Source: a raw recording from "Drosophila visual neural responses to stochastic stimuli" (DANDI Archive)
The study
The authors altered ion channel expression in single cell types of the fly's motion-detection circuit, and used two-photon imaging in living flies viewing visual stimuli to ask how input timing sets the speed tuning of motion detection. T4 (light edges) and T5 (dark edges) are direction-selective cells.

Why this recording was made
It is one of many, not chosen for what it shows, and may be uneventful. By its label, this female is a genetic control: slo (slowpoke potassium channel) overexpression transgene with no target cell type. T4 and T5 express GCaMP6f, brighter when calcium rises. Left panel: fluorescence, fixed contrast. Right panel: dF/F against each pixel's 25th percentile in this clip, black -38.5%, white +279.3%. The clip covers 0-59.69 s in 195 frames, each averaging 4 raw frames (1-780 of 12762), about 0.3 s per frame; this assumes the stated 13 Hz (the series header says 3 Hz, taken to be an error). Averaging and 1 px smoothing blur fast events. Frames appear already motion-corrected, so jumps or black margins may occur; bleaching is uncorrected. Stripes or uniform flicker are probably stray stimulus light. The session included sine-wave gratings, but the stimulus during this clip and its timing are not stored. Scale is unknown; orientation may be rotated or mirrored. No structures are labelled.

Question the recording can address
Does calcium fluorescence in T4 and T5 change during this minute, and if so where and when?

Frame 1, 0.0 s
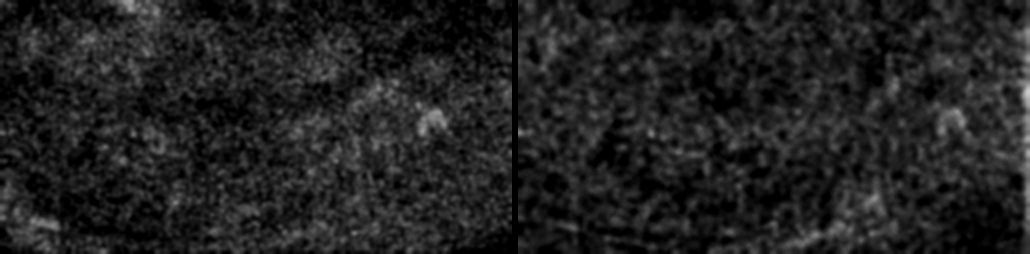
T4 and T5 cells turn the fly's visual input into direction-selective signals. From other work, T4 dendrites in the medulla compare inputs signalling brightening and T5 dendrites in the lobula compare inputs signalling darkening. The input neurons report neighbouring points in space with different delays, so a T4 or T5 cell responds best when an edge crosses them in one order. Axons of both types end in four lobula plate layers, one per preferred direction. Depolarisation opens calcium channels, and GCaMP6f brightens as calcium rises. Slowpoke is a calcium-activated potassium channel that can speed repolarisation, so altering it in an input could shift speed tuning. This control carries the transgene with no cell type driving it, so the circuit should behave near normally.

At the start most of the T4/T5 tissue is quiet, with weak, grainy GCaMP fluorescence and dF/F close to baseline. One small arched profile is brighter than its surroundings and also above its own baseline, so a terminal or neurite there may hold raised calcium, though one frame cannot exclude a slight shift in tissue position. A fainter patch nearer the lower margin is also modestly raised. The layers cannot be identified here, and whether a stimulus is on is unknown.

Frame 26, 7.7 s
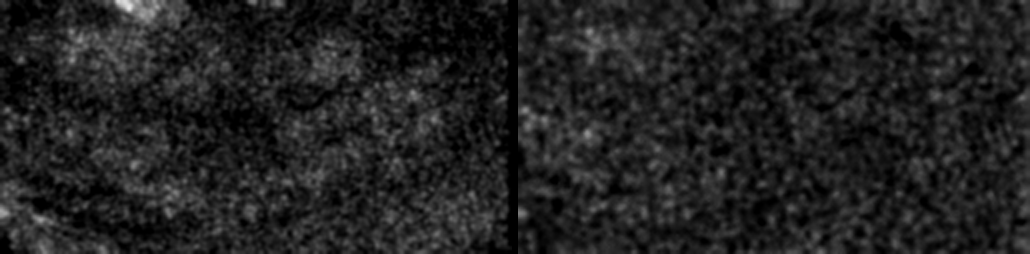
A small group of T4/T5 neurites, perhaps a single cell's arbor, went through a brief calcium transient. The arched profile was already near the top of the dF/F range by 0.3 s, stayed there to about 1.5 s, dipped once at 1.8 s, recovered, then had partly faded by 2.5 s and was near baseline by 3.7 s. This supports the earlier suspicion of raised calcium there, since tissue shift alone would hardly produce so strong and local a rise. Calcium entry through voltage-gated channels, then clearance and GCaMP6f unbinding, probably explains the time course; the single-frame dip may be tissue movement.

A separate, smaller neighbour lit up at 2.5 s and was quiet by about 3.4 s. Its lag might reflect an edge crossing adjacent visual columns, or unrelated activity. The arch rose again weakly at 6.2 s and was gone by 7.1 s. Most tissue stayed quiet, unlike the broad response expected to an effective wide-field grating, so spontaneous or local input is plausible. At 7.7 s faint patches on the opposite side are just above baseline, too weak to judge alone; the tissue has not visibly shifted, so they may be the start of a rise there.

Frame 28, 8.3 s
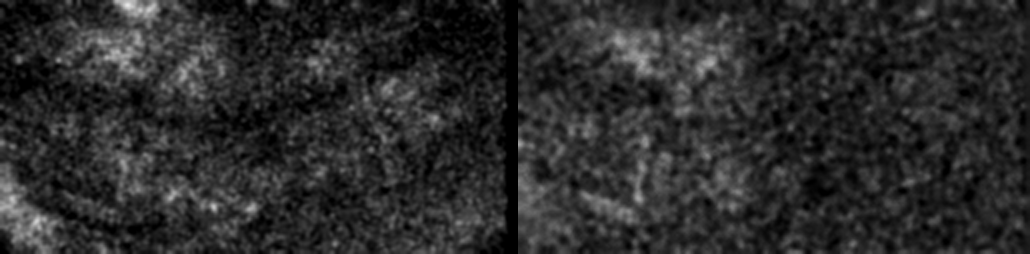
Calcium now appears to be rising in many T4/T5 processes on one side of the tissue, a broader and weaker event than the earlier single-arbor transient, and probably because the fly's screen has changed. The faint upper patch seen at 7.7 s strengthened by 8.0 s, and a neighbouring patch became clear by 8.3 s. Below them, thin processes rose modestly above baseline, while a small spot bright at 8.0 s had already faded.

A diffuse background also begins to climb across the frame from 8.0 s. Stray light from a brightening screen would add such a background, but it cannot make the upper patches and thin processes rise so far above their surroundings, so those are probably calcium. Four other control flies of this study brighten at 8.0-8.6 s too, which favours a scheduled stimulus over spontaneous firing or a chance focus change.

Because neighbouring T4/T5 cells view neighbouring points in space, shared drive to part of the visual field could raise calcium in such a region, with GCaMP6f still climbing after onset. The lower corner on this side brightens at the same moment, with no shift of the tissue large enough to explain it.

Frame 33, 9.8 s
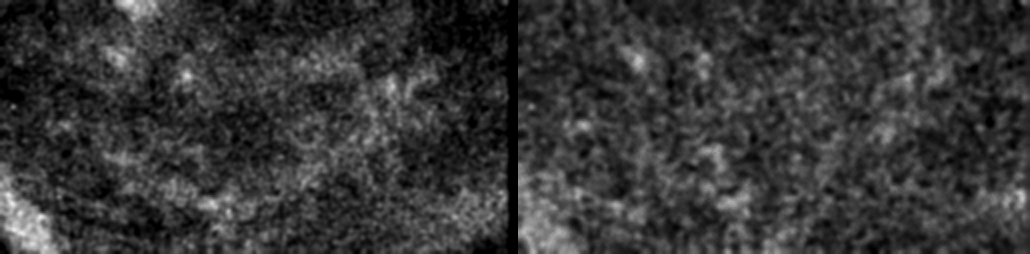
The weak calcium rise is held near where it began and joined by further T4/T5 groups, rather than travelling across the tissue. The outer upper patch stayed above 120% dF/F to 9.8 s while shrinking toward a small spot, and its neighbour also narrowed without moving. Small spots along the lower middle climbed from about 65% to 120% between 8.0 and 9.2 s and held there, a patch nearer the middle rose briefly at 8.9 s, and a group on the previously quiet far side became modestly raised by 9.8 s. Sustained input to cells viewing one part of the scene, with calcium entry roughly balancing clearance, would give such a plateau.

Much of the diffuse band on the far side is probably not calcium. The background has climbed to roughly 30% dF/F over most of the frame, as stray light from a brightening screen would do, and it strengthens weakly fluorescent layers most in dF/F. The thin processes along the lower margin on the leading side and the bright tissue at the corner beside them have also risen well above this background, and stay in place, so they are better explained by signal in those structures than by a tilt or focus change.

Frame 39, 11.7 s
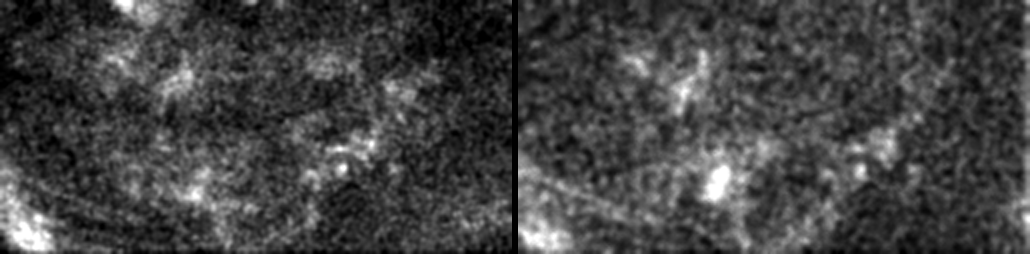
Separate groups of T4/T5 neurites now fire strong calcium transients one after another, in a front that starts at one side of the tissue and moves toward the middle. A patch on the side where the earlier rise began appeared at 10.5 s, peaked at 10.8 s and had halved by 11.1 s, when the outer upper patch peaked. Its inner neighbour and a lower-middle patch peaked at 11.7 s, and small spots had risen farther across.

An edge crossing retinotopically arranged cells would recruit them in this order, each group firing as the edge reaches its part of the visual field. In four other control flies a front sweeps the same way across the tissue within about a second of this one, so a scheduled moving stimulus is far likelier than spontaneous firing. It differs from the rise at 8 s, when the two upper patches came up together and stayed.

The added background is still climbing. If that is screen light, a light edge is probably sweeping over the display, which from other work should drive T4 cells more than T5 (PMC7069908), but the stimulus is not recorded.

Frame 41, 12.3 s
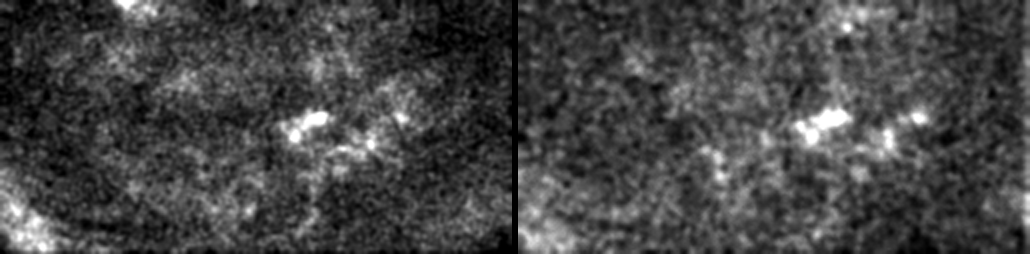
A compact group of T4/T5 neurites beyond the middle of the tissue has fired a strong calcium transient, extending the sequence toward the far side. It was near baseline at 11.7 s, showed a short streak at 12.0 s, and by 12.3 s was a cluster of bright swellings at the top of the dF/F range, perhaps one cell's varicose arbor or a few neighbours. A group just outward had already risen by 12.0 s, and a spot farther out rose over both frames, while the inner upper patch faded.

Calcium entry driven by a moving feature reaching these cells' part of the visual field explains this steep rise and its place in the order, with cells behind the front clearing calcium as those ahead fire. The matching sweep at this time in other control flies makes spontaneous firing an unlikely explanation.

The lower-middle patch broke into weak fragments as the front left it, a fall expected when its input ends. Layers at the lower margin blurred a little, so tissue movement may shape some outlines, but it hardly explains a cluster that rises far more than its surroundings.

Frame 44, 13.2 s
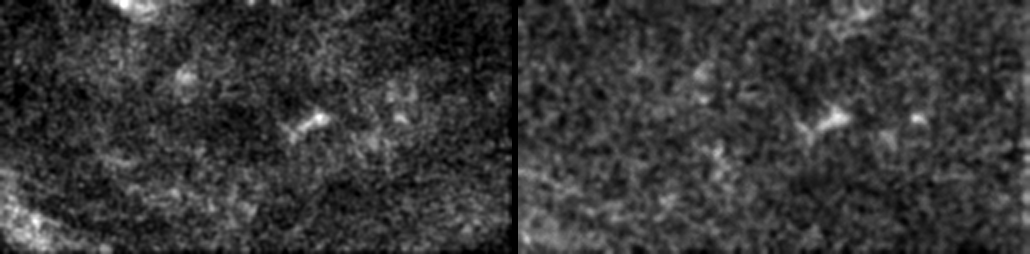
The strongly active T4/T5 arbor is now recovering, as the wave of local activity passes. The cluster held the top of the dF/F range through 12.6 s, then faded quickly. By 13.2 s it was a thin, forked neurite with one swelling still raised, a shape that favours a single cell's branching arbor. Calcium pumping and GCaMP6f unbinding after input ended probably explain the fall, and the larger swelling may simply clear more slowly or have started higher, since the peak was clipped.

The patch just outward was brightest at 12.0-12.3 s, kept a broader outline at 12.6 s, then had largely faded by 13.2 s, while the outermost spot, at its peak by 12.3 s, dimmed more gradually. These outer groups therefore fired with the arbor or slightly before it rather than waiting their turn. The overall order from the leading side still holds, but cells with different direction or contrast preferences, or a front lying oblique to this curved tissue, could blur it locally. The arbor stayed in place as it faded, so motion is unlikely to be the main cause.

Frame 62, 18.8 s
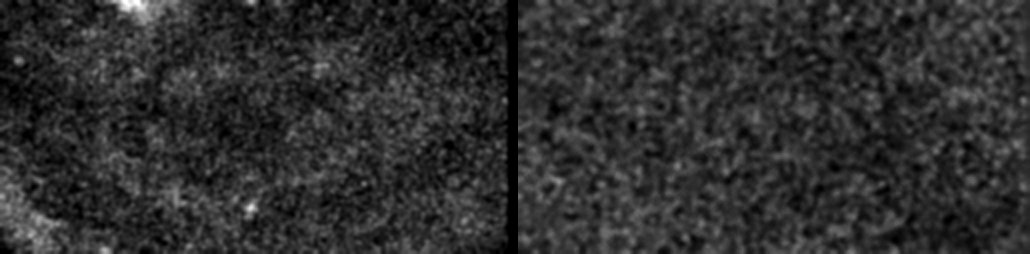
The front reaches the far edge of the T4/T5 tissue, and the neurites then return to rest. The forked arbor was a faint trace by 14.2 s and had merged with its surroundings by 15.1 s, a decay of a second or two that fits calcium clearance and GCaMP6f unbinding. At 13.8 s a bundle of thin processes along the far lower margin lit up to about 200% dF/F in one step, was patchy at 14.2 s and had gone by 15 s. A far-side bundle of fine processes does the same at 14.2-14.5 s in another control fly, so this is probably calcium in neurites serving the last positions the stimulus crossed, not tissue moving through focus.

From about 16 s to 18.8 s no compact group fires. The tissue is not fully back to its starting state, however: a diffuse background stays about 20% above the level before 8 s, probably because the screen remains bright, and the thin processes along the lower margin on the leading side stay raised above it, fading slowly. A steady bright scene without motion would leave most T4/T5 cells with little effective drive. The lower-middle spot visible in raw fluorescence has no matching dF/F rise, so it is probably a resting bright structure.

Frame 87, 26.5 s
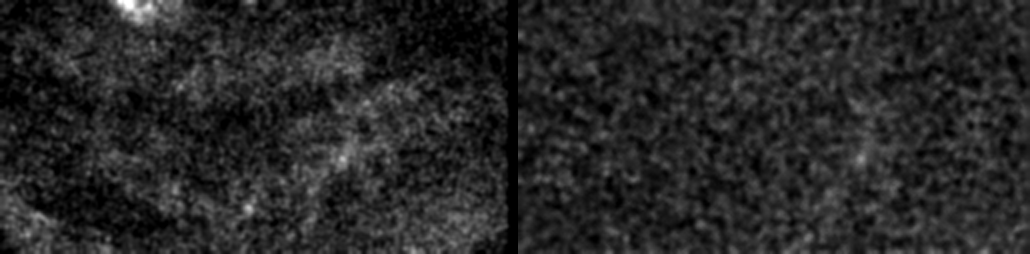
After several seconds without local firing, a second front of calcium crosses the T4/T5 tissue in the same direction as the first. A lower patch on the leading side was raised at 23.4 s, a compact upper spot and lower-middle processes at 24.0-24.3 s, and neurites beyond the middle at 24.6 s, including a bright swelling that lasted to 25.5 s. At 26.5 s only a weak remnant of that swelling persisted, consistent with calcium clearance and GCaMP6f unbinding. The upper spot was sharp and compact, so a focus change is a poor explanation.

Many sites that fired in both sweeps did so about 12.3 s after their first peak, and four other control flies show a second sweep in the same direction at this time. A scheduled stimulus moving again over retinotopically arranged cells is therefore the best explanation.

The diffuse background falls as this front crosses and is back near its early level by 27 s. If that background is screen light, the second edge is probably a dark one, which from other work should drive T5 more than T4 (PMC7069908). The response is weaker than the first, as fewer or less strongly driven cells would give.

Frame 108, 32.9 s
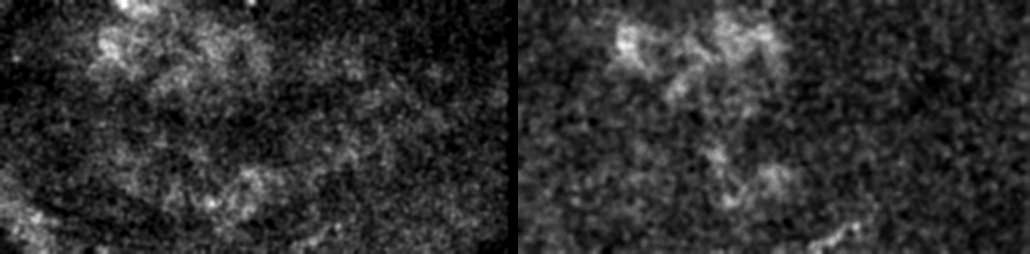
After about three quiet seconds, many T4/T5 processes raise calcium together, in the broadest strong response so far. The swelling beyond the middle faded into its surroundings by about 29.5 s, and dF/F stayed near baseline through 32.3 s. The rise began at 32.6 s in the outer upper group, and by 32.9 s a wide group of branching upper processes was bright, with a lower-middle patch also raised across a weaker gap, while most of the far side stayed quiet.

A rise this steep over many neurites suggests shared synaptic drive, probably from a feature or moving pattern covering part of the visual field. The two groups could be terminals or dendrites in different layers serving nearby retinotopic positions, but this is a guess. It starts in the upper groups that led the rise near 8 s, about 24.6 s earlier, again as the diffuse background begins to climb, and four other control flies brighten within about half a second of it. A repeating stimulus schedule is therefore likely.

The thin process at the far lower margin lit up at 32.6 s, with the onset. It is the same bundle that fired at 13.8 s, and far-side processes in another control fly light at this moment too, so it probably carries calcium rather than marking a focus shift.

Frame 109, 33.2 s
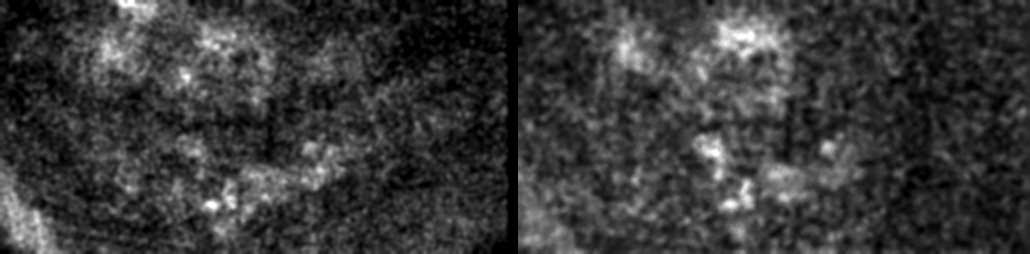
The shared calcium response is spreading inward across the T4/T5 tissue within about 0.3 s. The outer upper group is scarcely dimmer than at 32.9 s, while the inner upper group has strengthened by nearly half. The lower-middle patch has become several compact bright swellings, and a group farther toward the quiet side has risen from near baseline. The far side is otherwise still at rest.

A feature or brightening that spreads over more of these cells' visual field would recruit the inner groups while the first ones are still driven, so new calcium entry outpaces clearance overall. The swellings are probably varicosities on axon terminals or neurites.

The lower corner on the leading side brightened sharply, just as it did after 8 s, so it follows the episode rather than a chance shift of the tissue, which is steady here. The thin far-margin process faded from its peak within a frame. In fly L2 neurons a related sensor, jGCaMP7f, falls by half in about 0.28 s (PMC10060165), so a brief calcium signal ending there could fade this fast, and no focus change is needed.

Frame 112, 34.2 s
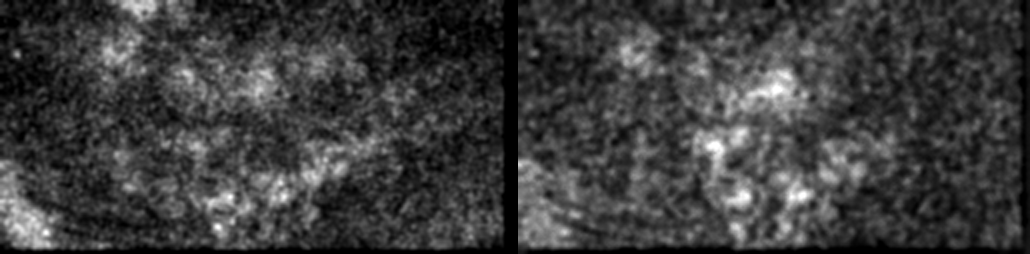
The calcium response has passed its widest extent and its leading edge now turns back through the T4/T5 tissue. At 33.5 s the small spot beyond the lower middle grew into a cluster of bright swellings near the top of the dF/F range, while weaker elevation extended through the upper processes. By 34.2 s that cluster had roughly halved, yet the upper patch just behind it was at its peak, having strengthened since 33.5 s, and the lower-middle swellings stayed raised.

The farthest cluster therefore peaked first and the group nearer the leading side followed, an order opposite to the sweeps of 11 and 24 s. An edge moving the other way over the same retinotopically arranged cells could produce it, on top of the broad response that had just spread inward. Staggered input, with calcium entering some cells as others clear it, would explain groups rising and fading at once; cells with different direction or contrast preferences could add to this.

The black margins from 33.8 s show that the tissue shifted slightly, which may alter some outlines. Movement alone poorly explains groups rising and fading in opposite directions.

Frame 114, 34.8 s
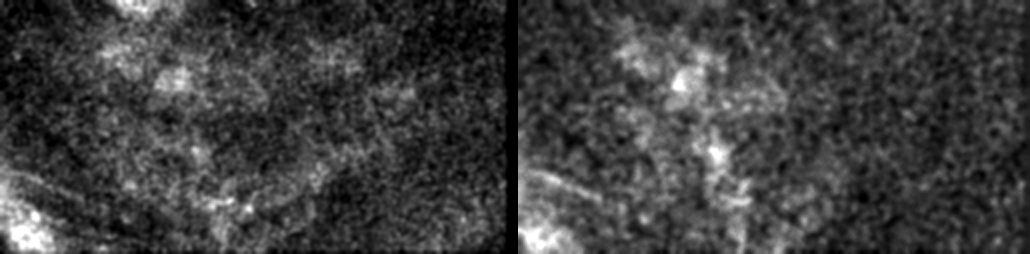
A front of T4/T5 activity is travelling outward, toward the side where this episode began, as the inner groups clear calcium. The upper patch that peaked at 34.2 s shrank to a thin streak by 34.5 s and faint specks by 34.8 s, and the farther lower swellings also faded. Meanwhile a patch nearer the leading side doubled, from about 120% to 235% dF/F, between 34.2 and 34.8 s. Between them, a swelling with a thin stalk peaked at 34.5 s and is still raised, probably a varicosity on a neurite sustained by recent calcium entry.

An edge moving in the opposite direction to the earlier sweeps would recruit these retinotopically arranged cells in this order. Other control flies show the same reversal at this time, so it is more likely stimulus motion than chance.

A thin process along the lower margin on the leading side, with the bright corner beside it, is now clearly raised. It is a different structure from the far-margin process that flashed at 32.6 s; it was also raised after 8 s, while the background was high. It lies in the same place each time, so sustained calcium in a bundle of neurites is likelier than a focus change.

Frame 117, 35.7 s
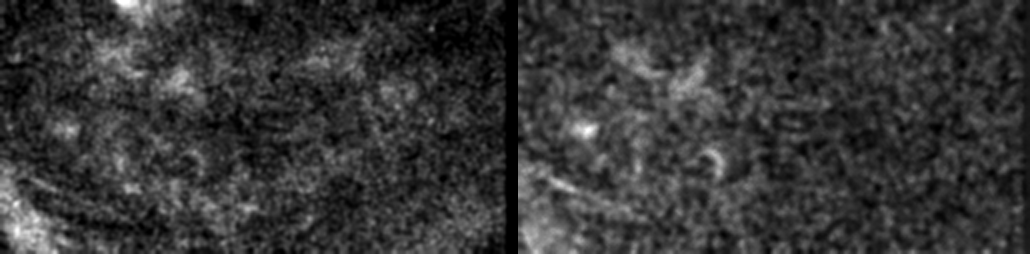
The outward front completes its passage to the leading side of the T4/T5 tissue, as weaker local transients replace the broad response. The inner of two upper patches was brightest at 34.8 s, its outer neighbour peaked at 35.1 s, and a small spot beyond both appeared at 35.1 s and became a compact patch that peaked at 35.4 s and stays raised at 35.7 s. The upper pair is now only modestly elevated and the lower-middle swellings are near baseline, probably because calcium is being cleared and GCaMP6f is unbinding.

This order exactly reverses that of 10.8-11.7 s in the same three groups. An edge crossing their part of the visual field in the opposite direction would do this, and the same reversal in other control flies argues against independent local inputs. That one group fires in both passes need not mean its cells lack direction preference: each patch may mix neurites of cells tuned to different directions, which lie close together in the lobula plate.

The stalked swelling faded to a thin curved neurite. The process along the lower margin remains raised while these groups clear, so its signal is more sustained than theirs.

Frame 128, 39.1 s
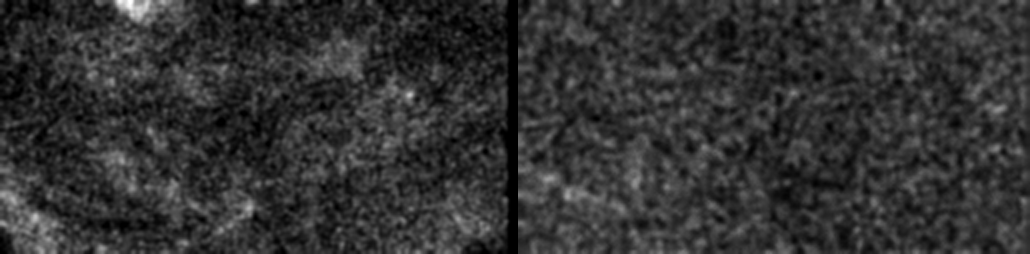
T4/T5 neurites return to rest, ending the episode that began near 32.6 s. The upper pair was barely above the background by 36.3 s, and the curved neurite had shrunk to a small spot that was gone by about 36.9 s, as expected when input stops, calcium is cleared and GCaMP6f unbinds. The side patch, last in the outward order, faded over about 0.6 s after the front passed it; little T4/T5 tissue lies farther out for the front to reach.

Two signals outlast the local firing. A diffuse background stays about 25% above its dark-phase level, as it would if the screen were still bright after the edge had passed. The thin process along the lower margin on the leading side also stays raised above that background and weakens only slowly to 39.1 s, keeping its position throughout. It behaved the same way after the first sweeps, so it probably holds a sustained calcium signal that follows the bright scene, unlike the brief transients of the groups that follow motion; whether it is a bundle of T4/T5 axons cannot be told. Steady light without movement probably gives most T4/T5 cells little effective drive.

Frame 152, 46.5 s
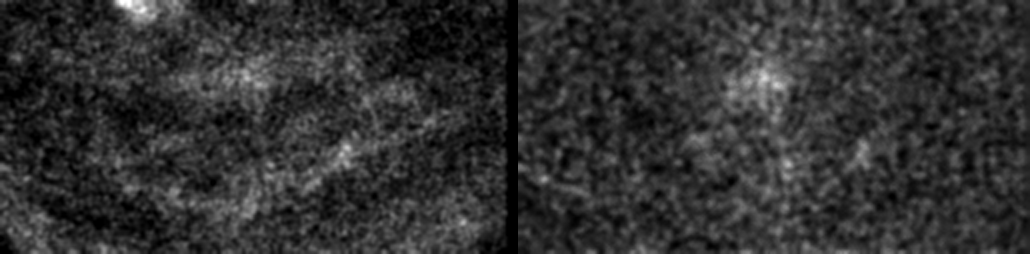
T4/T5 neurites show no clear local firing for several more seconds, then a front of calcium begins near the middle of the tissue. From 39.1 to 45.2 s no group rises clearly above the background, so the cells were probably receiving little effective drive under a steady bright scene. At 45.8 s a small upper patch beyond the middle rose, and by 46.5 s a diffuse upper-middle patch nearer the leading side is raised, with weaker elevation below it and a small spot farther across.

That upper-middle patch last peaked at 34.2 s, 12.3 s ago, which is the interval between the first two sweeps. Other control flies also begin a response at about 46 s. Synaptic input from a second edge reaching these cells is therefore likelier than spontaneous firing. No group on the leading side has fired yet, as expected if the edge again moves outward.

The layers became clearer in raw fluorescence at the same time, but the tissue did not visibly shift, so focus is at most a minor contributor. The response is weaker and more diffuse than at 34 s. The thin process on the leading-side margin persists through this period, with the raised background.

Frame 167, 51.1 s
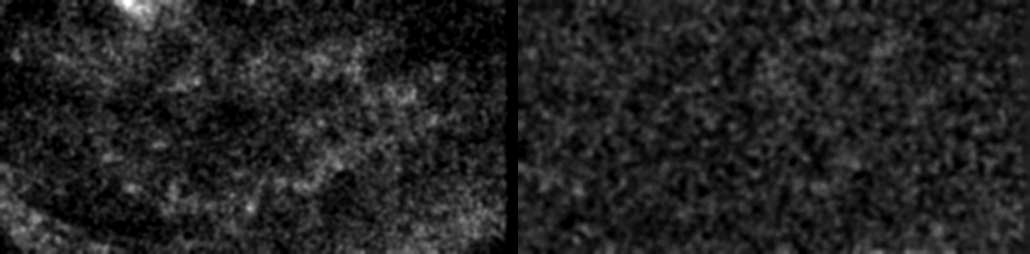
The front travels outward to the leading side of the T4/T5 tissue, which then returns to rest. The upper-middle patch that peaked at 46.5 s had faded by 47.1 s; as it faded, processes partway to the leading side rose at 46.8-47.1 s, a compact side patch peaked at 47.4 s, and a patch at the outermost upper edge peaked at 47.7 s. By 48.3 s all were near the background, apart from a small curved remnant beyond the middle.

This repeats the outward order of 34.2-35.4 s, with many sites firing about 12.3 s after their last turn, and four other control flies show the same outward sweep. A second edge moving in that direction over retinotopically arranged cells is the best explanation. Each group's quick fall fits the front moving on and calcium being cleared.

The diffuse background fell from about 48 s and was near its low level by 51 s. If it is screen light, this edge probably darkened the scene, which should favour T5 (PMC7069908). The thin process on the leading-side margin faded with it, again following the bright phase rather than a change in tissue position. From 49.5 s no clear local response remains.

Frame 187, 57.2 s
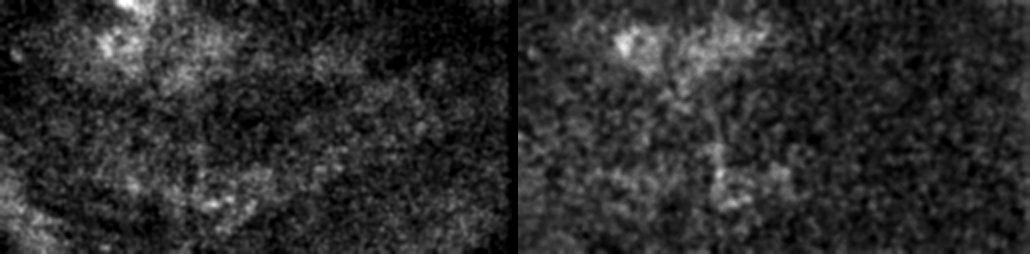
After about seven seconds without local firing, many T4/T5 neurites raise calcium together again on the leading side, for the third time at this spacing. dF/F stayed near baseline through 56.6 s. The outer upper group rose first, at 56.9 s, around a bright swelling; by 57.2 s the upper group beside it and a lower-middle cluster of swellings had joined, while the far side remained at rest.

The onset comes about 24.3 s after the one at 32.6 s, which itself followed the first by about 24.6 s, and the pattern of active groups closely matches that at 32.9-33.5 s. The diffuse background starts to climb at the same time, and four other control flies brighten within about 0.6 s. This points to shared synaptic drive from a scheduled stimulus whose start these cells view, although the stimulus itself is not recorded.

A thin raised process now runs from the lower cluster toward the upper groups. Upper and lower groups may therefore include parts of the same cells, such as axon and terminal branches, which modifies my 32.9 s guess of separate layers serving nearby positions; a chance overlap of neurites is possible. Movement poorly explains such strong, compact rises.

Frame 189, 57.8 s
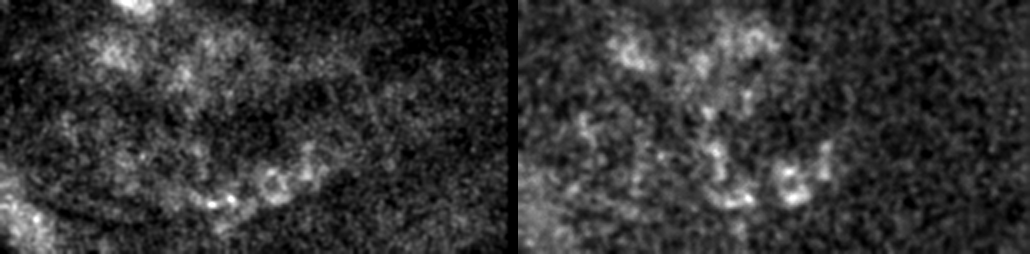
Calcium is now spreading inward through the lower T4/T5 neurites while the upper groups stay active. The lower-middle swellings strengthened first. The group beside them, only weakly raised at 57.2 s, brightened on one edge by 57.5 s and was a ring of bright swellings by 57.8 s, when a short process farther inward also rose from near baseline. The far side remains at rest.

This stepwise recruitment resembles the 33.2-33.5 s spread, so a feature crossing retinotopically arranged cells is again plausible. The swellings are probably varicosities where calcium enters during depolarisation. The upper groups broke up slightly without clearing, so input there probably continues, and no single front replaces one group with the next.

The thin process linking upper and lower groups now appears as separate beads, which could be varicosities on one neurite, but the link stays unproven. The lower corner on the leading side is brightening, as it did within a second of both earlier onsets, so it belongs to the response or the brighter scene rather than to a chance movement of the tissue.

